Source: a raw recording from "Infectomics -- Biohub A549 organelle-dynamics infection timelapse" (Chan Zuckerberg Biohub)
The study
The archive films live A549 human lung adenocarcinoma cells carrying fluorescent reporters, with or without flavivirus, on a light-sheet and label-free microscope. With this marker there are 16 Zika fields (well B3) and 4 uninfected fields (well A3). Fields of one well may overlap.

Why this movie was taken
It is one recording of a systematic collection on organelle dynamics during infection, not chosen for what it shows. Cells received Zika virus at MOI 5. Left: fluorescence, green = TOMM20 (mitochondria; inferred, as the archive labels the wells G3BP1), magenta = pAL17, a viral infection reporter. From general knowledge, not the record, such sensors are anchored in the endoplasmic reticulum and enter the nucleus once cut by the viral protease. Right: label-free phase, one plane. 67 frames, 30 min apart, 3 to 36 h after infection; 0.227 µm per pixel. Fluorescence is a projection that may miss part of the cell depth, at gamma 0.7, and bright parts can saturate. Bleaching, drift and focus are uncorrected. Twenty-one frames are black (empty in the archive); some others lack fluorescence or phase.

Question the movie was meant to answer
Do the reporter's distribution, the mitochondria and the cells' appearance change over this period, and if so when and in which cells?

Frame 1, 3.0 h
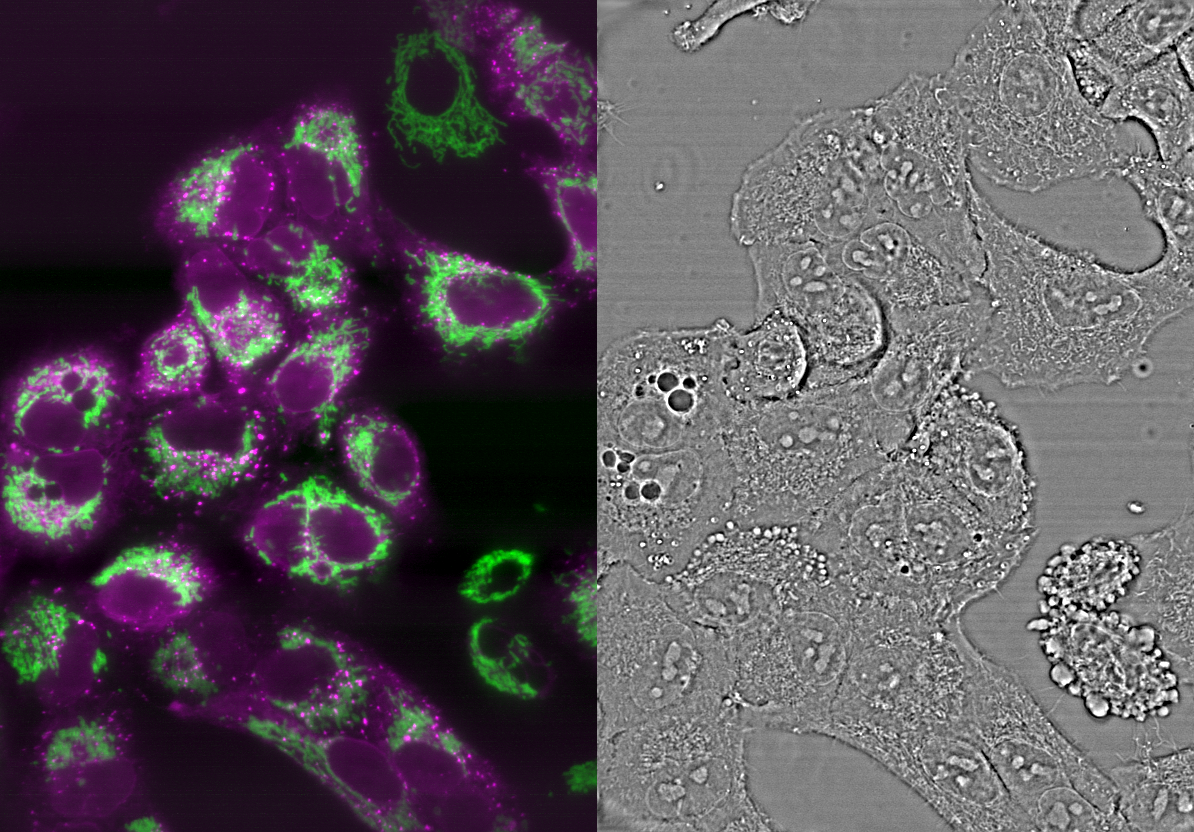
These A549 cells, a lung adenocarcinoma line, form a spread epithelial patch just as Zika virus should be starting its work. In other studies, flaviviruses enter by endocytosis, translate their RNA at the endoplasmic reticulum and cut the polyprotein partly with the NS2B-NS3 protease, then build replication sites in the ER membrane. If pAL17 works as such sensors usually do (PMC9640912), that protease would free it to enter the nucleus, while TOMM20 shows whether mitochondria keep their shape.

At 3 h most cells look intact: they lie flat, nuclei hold distinct nucleoli, and TOMM20 outlines threadlike mitochondria crowded around or to one side of the nucleus. pAL17 is already present as a smooth haze in many nuclei and as perinuclear puncta, perhaps lysosomes or aggregated reporter. Substantial protease activity is unlikely this early, so this nuclear signal is probably baseline, and only a later rise over it would suggest cleavage. Reporter level varies: one cell with a fine mitochondrial network and the two contracted cells beside the patch have almost none, so they could hardly report infection.

Those two contracted cells are covered in blebs, and two cells of the patch contain large vacuoles. Both conditions predate most expected viral damage, so they cannot readily be credited to Zika.

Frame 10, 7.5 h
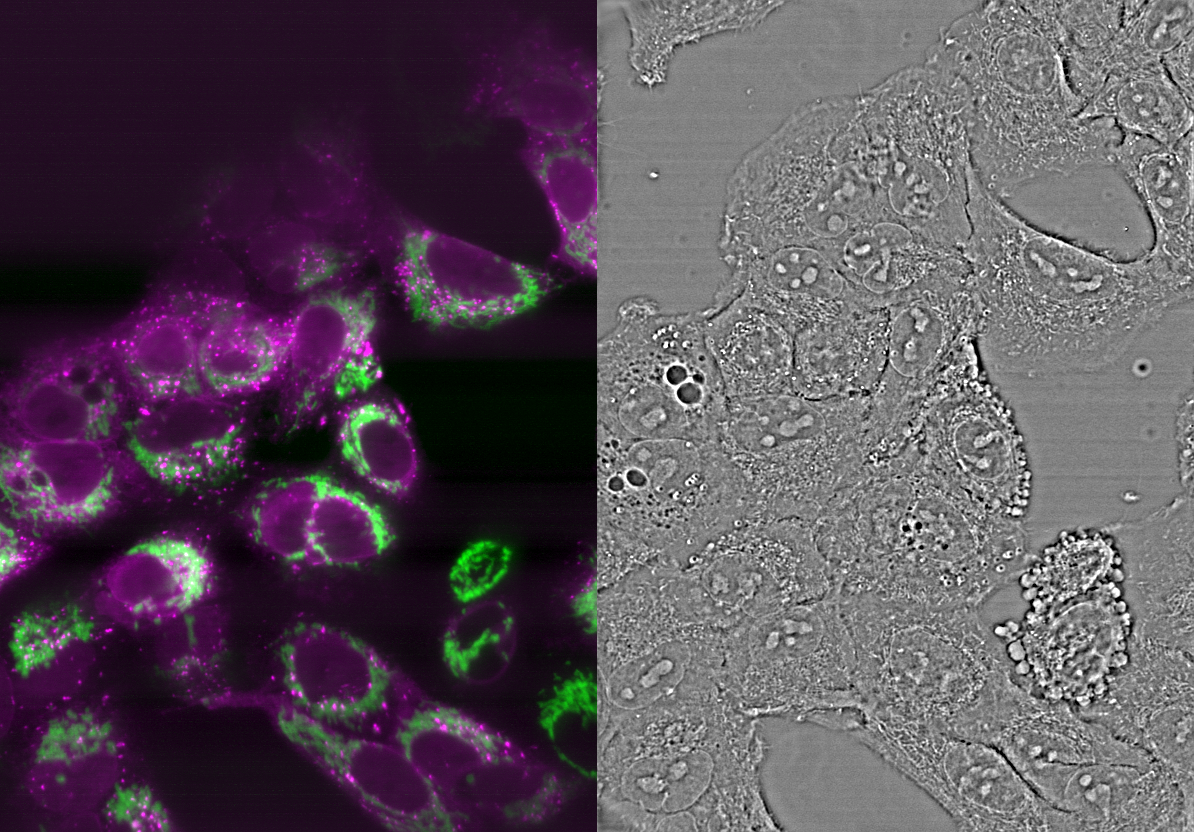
Zika has not yet visibly altered most of these cells by 7.5 h. pAL17 in nuclei stays near its 3 h haze, varying no more than the frame-to-frame flicker, so there is no sign of reporter cleavage. That fits a virus still building up protease, though uninfected cells would look the same.

The clearest change is spreading. Two compact, domed cells at the notch in the patch flatten between 4 and 7 h and seal against their neighbours, and their compact mitochondria spread into looser perinuclear rings. They may be daughters of a recent division, though none was seen. A tapered, blebbing cell margin nearby holds a clump of rounded TOMM20 bodies from about 4 h, suggesting local mitochondrial fragmentation. Small vacuoles or droplets also collect beside one nucleus of a close pair by 7 h.

The detached blebbing pair persists with clumped TOMM20, so it has neither recovered nor disintegrated. Upper cells lose fluorescence while phase shows them intact, so this is probably uneven imaging, not mitochondrial loss.

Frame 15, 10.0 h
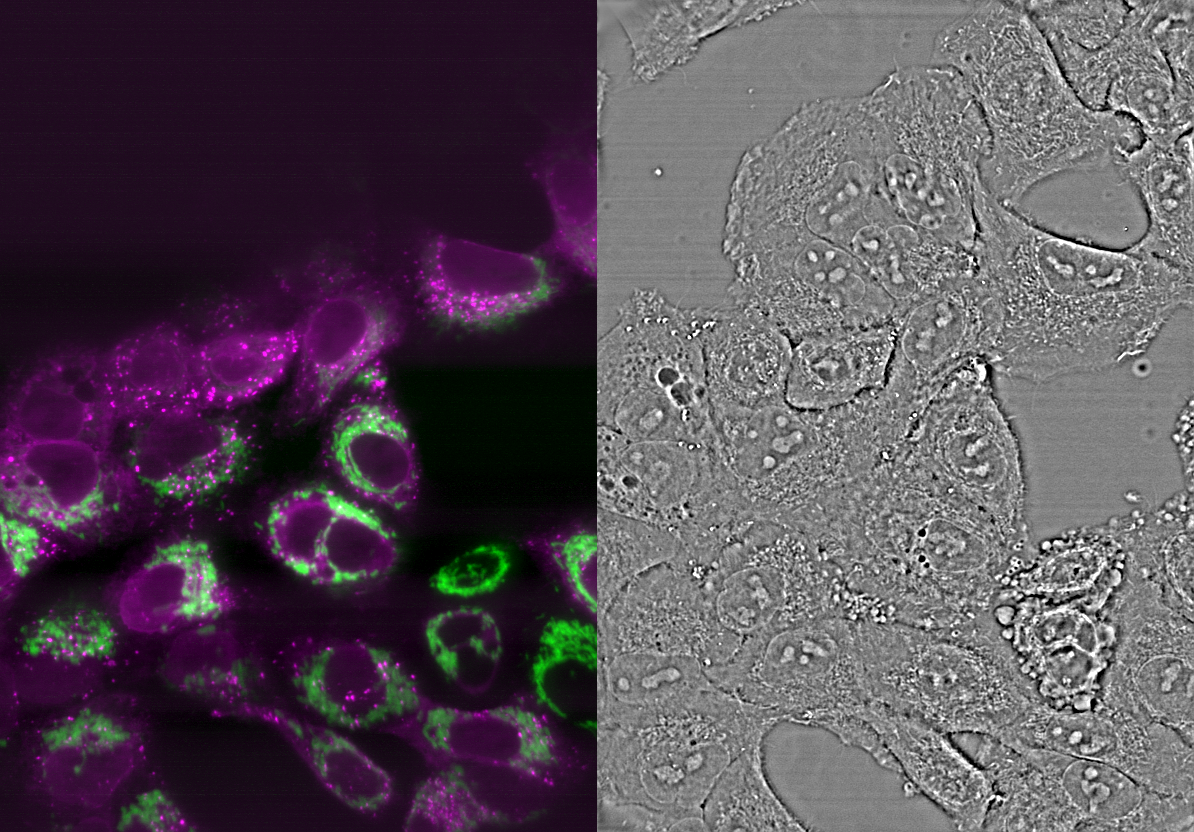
Contractility, rather than any clear viral effect, dominates this interval. The detached blebbing pair flattens and spreads by 8.5 to 9 h, its TOMM20 signal widening with the cell bodies, then rounds up and blebs again by 9.5 h. That reversibility corrects my earlier statement that the pair had not recovered: these cells are alive and cycling, probably because actomyosin tension in the cortex alternately overcomes and yields to adhesion.

Neighbours behave similarly. Two cells beside the lower gap pull into compact domes by 9 to 9.5 h and largely flatten by 10 h, while the blebs lining the cell at the cell-free gap resolve. One of the two notch cells that had spread contracts again from 9 h, its border standing out sharply. Uninfected cells can do all this, so Zika need not be involved.

pAL17 shows no sustained nuclear rise, so cleavage remains undetected. Threadlike TOMM20 reappears in the upper cells at 8.5 to 9 h before fading again, which supports uneven imaging over mitochondrial loss.

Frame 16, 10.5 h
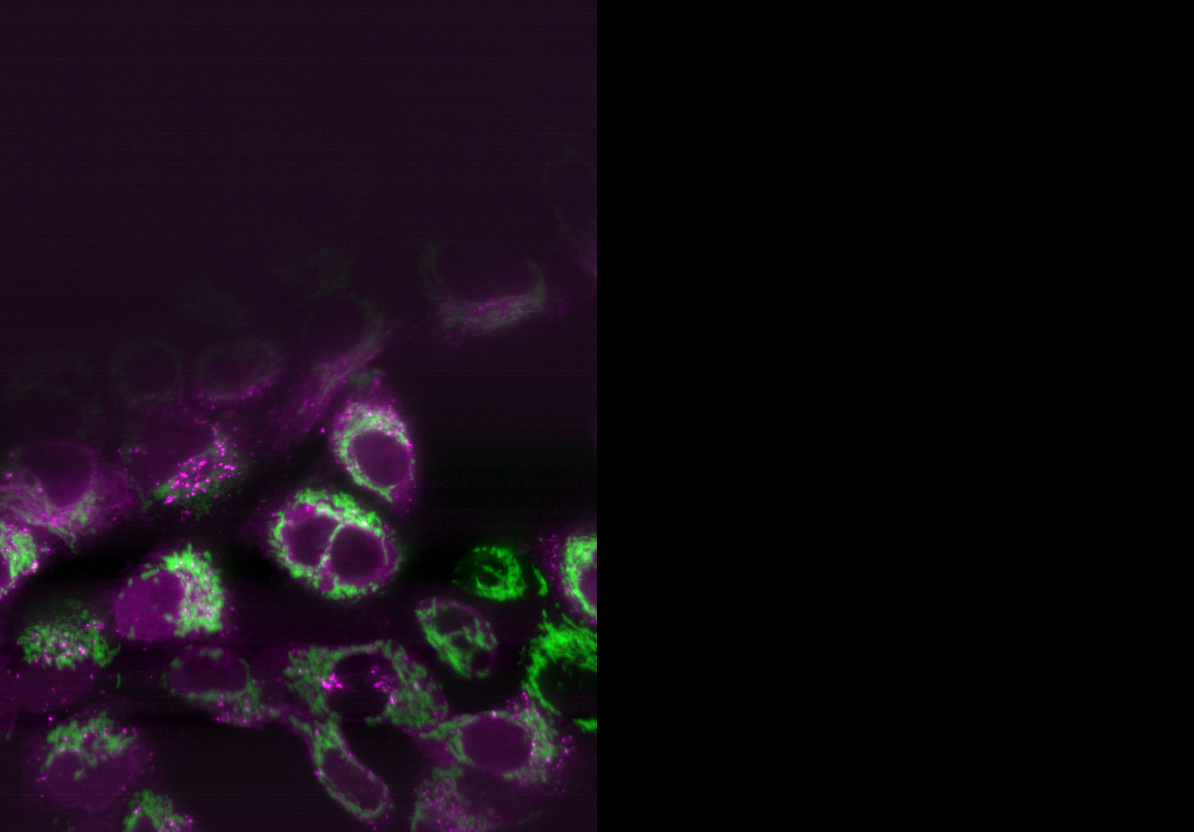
The mitochondria of these cells reorganize within 30 min while staying threadlike, so infection has not yet produced general fragmentation. In the blebbing pair, the upper cell's TOMM20 ring becomes a compact, curved bundle, and the lower cell's clumps resolve into strands crossing the cell. Motile mitochondria in a cell that is changing shape again would explain this, and it supports both cells being alive, but without phase I cannot tell whether they are spreading or contracting.

One cell below the close pair changes differently: its nuclear pAL17 haze largely disappears, and its puncta gather into two groups flanking the darkened centre. Entry into mitosis could do this, by releasing soluble nuclear reporter and gathering vesicles near the spindle poles, but its mitochondria remain widely spread and a shift in imaging depth is equally plausible. The loss is opposite to that expected from reporter cleavage, and no other nucleus clearly gains pAL17. The upper cells dim in both channels, consistent with the earlier uneven imaging.

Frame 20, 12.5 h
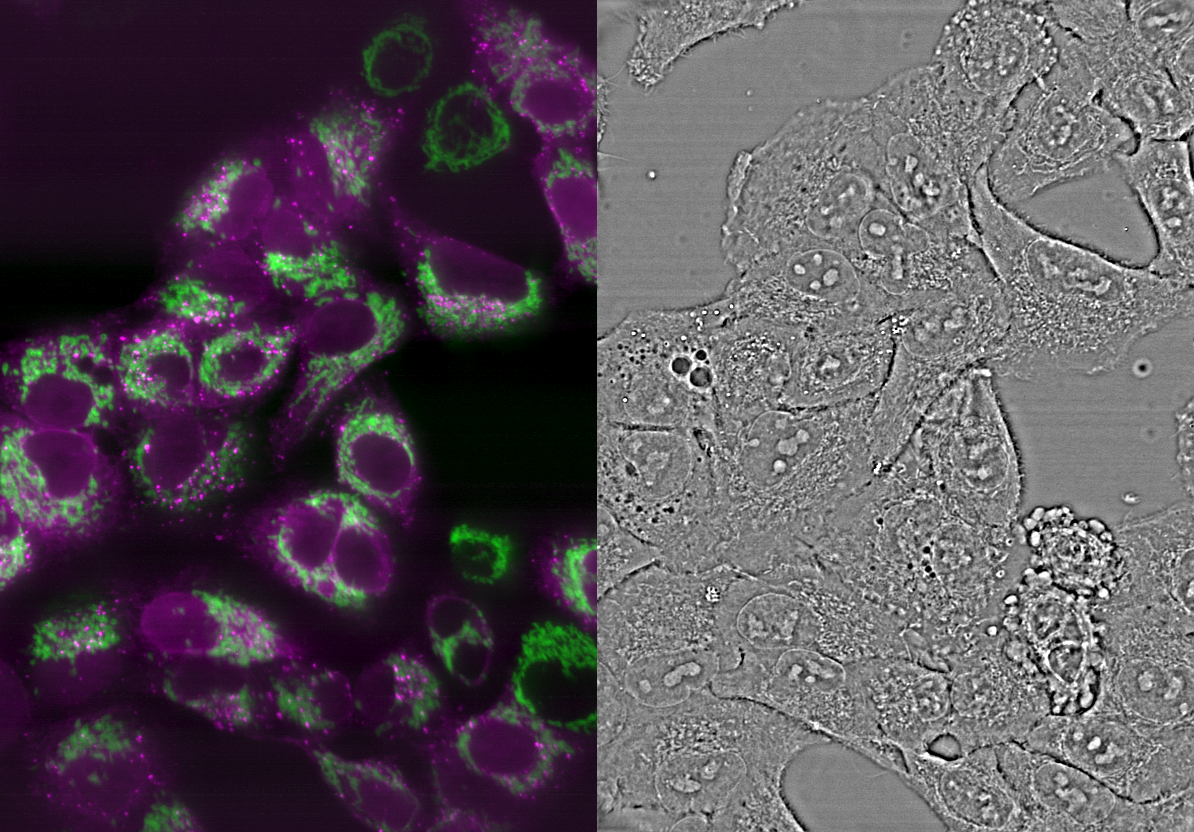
One cell completes division in this interval, so at least here the cell cycle is still running after Zika exposure. The cell below the close pair, whose pAL17 puncta had gathered into two groups at 10.5 h, is replaced by 11.5 h by two small, rounded cells, each with TOMM20 around it and a pAL17 cluster. By 12.5 h both have flattened, their puncta have scattered, and a faint haze marks their nuclei again. This settles my earlier doubt: the lost nuclear haze was mitosis, not an imaging-depth shift. The returning haze is probably reporter re-entering rebuilt nuclei, so it is not evidence of protease cleavage. Whether this cell was infected is unknown.

Threadlike TOMM20 is again clear in the upper cells, confirming they never lost their mitochondria. No nucleus shows a sustained pAL17 gain. The detached pair is still blebbing; its lower cell's mitochondria are squeezed between two rounded spaces enclosed by a faint pAL17 rim, and phase shows two rounded outlines there. As the reporter would mark a nuclear envelope, these are probably two nuclei.

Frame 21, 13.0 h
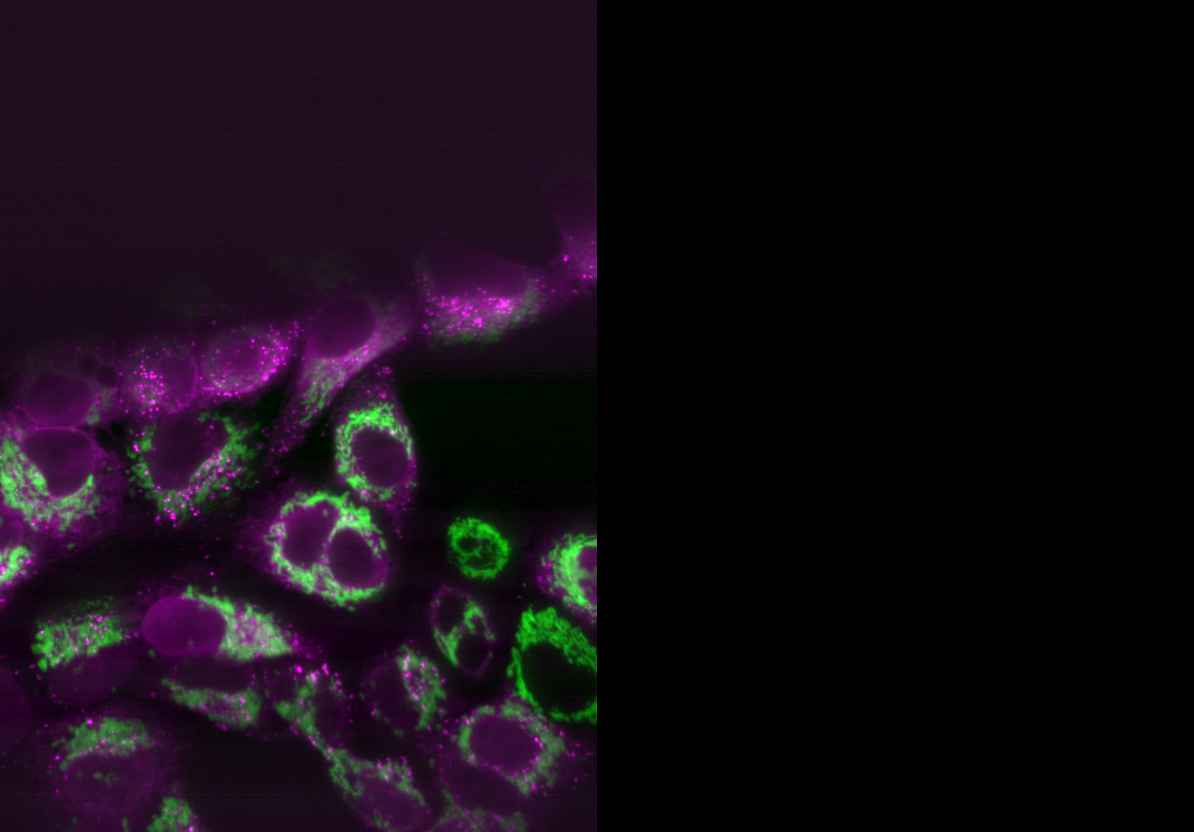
Mitochondria keep remodelling in intact-looking networks, with no sign of a Zika effect at 13 h. In the upper cell of the detached pair, TOMM20 closes from an open, uneven ring into a rounder one with an inner loop, while its neighbour's mitochondria still bridge two dark spaces. Continued changes in cell shape probably drive this, but without phase I cannot tell whether they still bleb.

Below the close pair, the likely daughters of the recent division remain flattened. One draws its mitochondria into a longer strand and the other keeps them beside its nucleus, as expected of cells settling back into interphase. The close pair's two nuclei share one mitochondrial ring, so they may belong to a single binucleate cell.

No well-imaged nucleus clearly gains pAL17. In the upper middle cells it stands out mainly because TOMM20 fades, part of the uneven imaging that blanks the cells above, so this is not evidence of cleavage.

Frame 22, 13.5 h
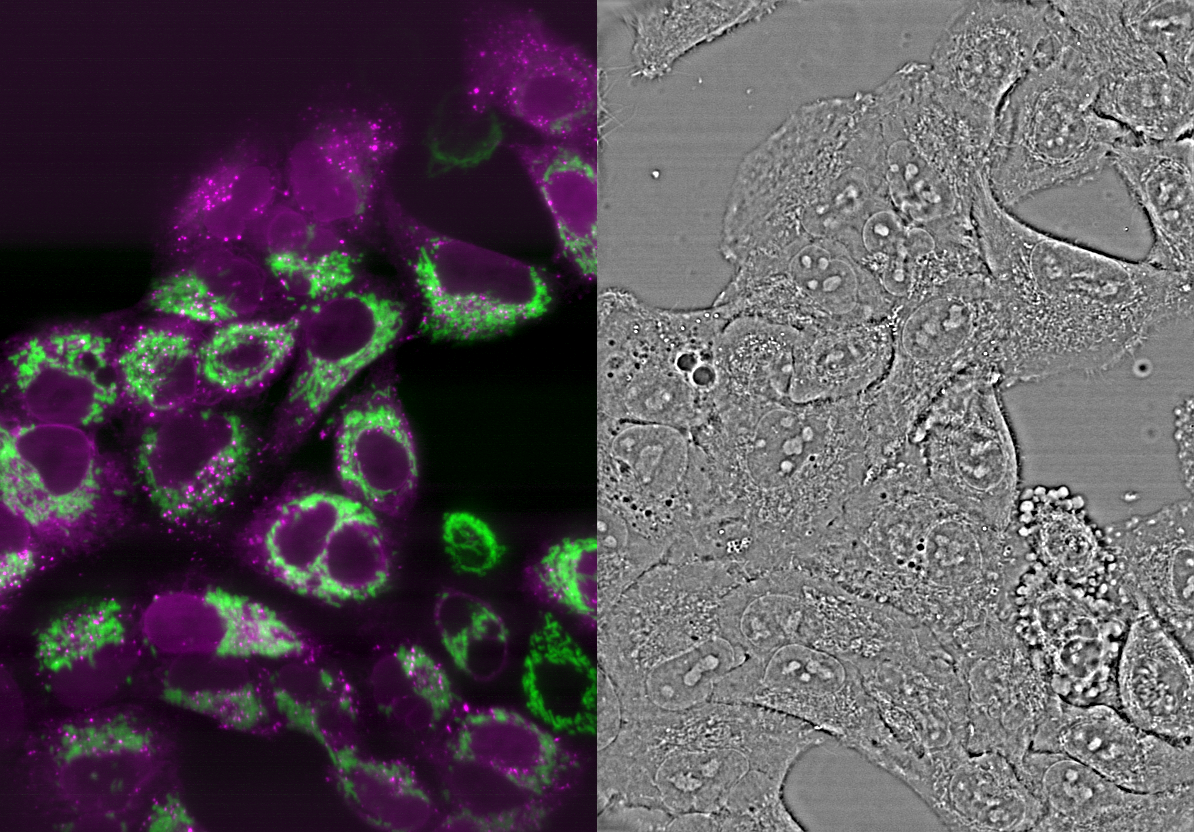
Zika still produces no clear protease response at 13.5 h. Most clearly imaged nuclei have lost between a sixth and nearly half of their pAL17 haze since 3 h. Reporter signal fades in uninfected fields too, so bleaching or falling expression probably explains it. The cell below the close pair is an exception: its nucleus keeps its 3 h level and therefore stands out, through high expression or perhaps a little early cleavage. TOMM20 returns as dense, threadlike networks in the upper middle cells, confirming that their earlier fading was uneven imaging.

Phase now answers the question left open at 13 h: both detached cells are heavily blebbed, as expected if contractile tension keeps peeling membrane off the cortex. Yet the upper cell's mitochondria shift from a round ring to an oval crossed by fine strands, so they remain motile and the cell is probably alive.

In a cell at the patch edge, large vacuoles sit where the TOMM20 network has holes, so they apparently push mitochondria aside. Such vacuoles were present at 3 h and need not be viral. The close pair shows no clear border between its nuclei, modestly supporting a single binucleate cell.

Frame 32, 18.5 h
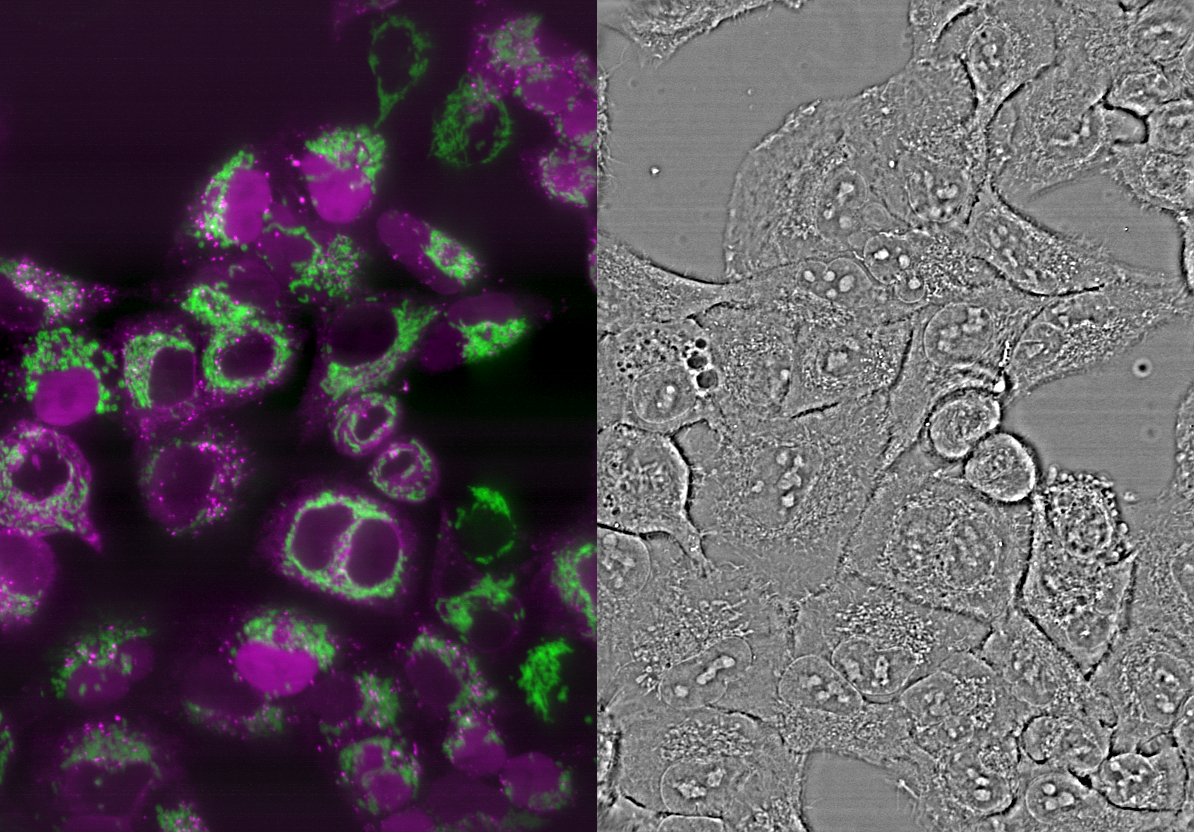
Zika protease activity now probably becomes detectable, but only in some cells. By 15.5 to 16 h nuclear pAL17 has risen in two upper cells and in the bright cell below the close pair, and by 18.5 h it is about double their 13.5 h level. The vacuolated edge cell follows: it is only slightly above its faint haze at 16 h but strongly filled at 18.5 h. Neighbouring nuclei stay dim, and uninfected fields only fade over these hours, so cleaved reporter entering nuclei fits best. The bright cell's steady early level may already have included some cleavage. Mitochondria in the vacuolated cell look shorter and rounder, but most networks remain threadlike and these cells stay spread.

Cells keep dividing. A large cell beside the upper gap is two cells by 15.5 h, and the cell above the close pair is replaced between 16.5 and 18.5 h by two small rounded cells, probably daughters, without strong nuclear pAL17. A left-edge cell contracts and loses its nuclear haze, probably entering mitosis. The close pair's nuclei share one cell outline, strengthening the binucleate reading. The detached pair's lower cell loses its blebs and spreads, and phase shows two nuclei with nucleolus-like bodies in it too.

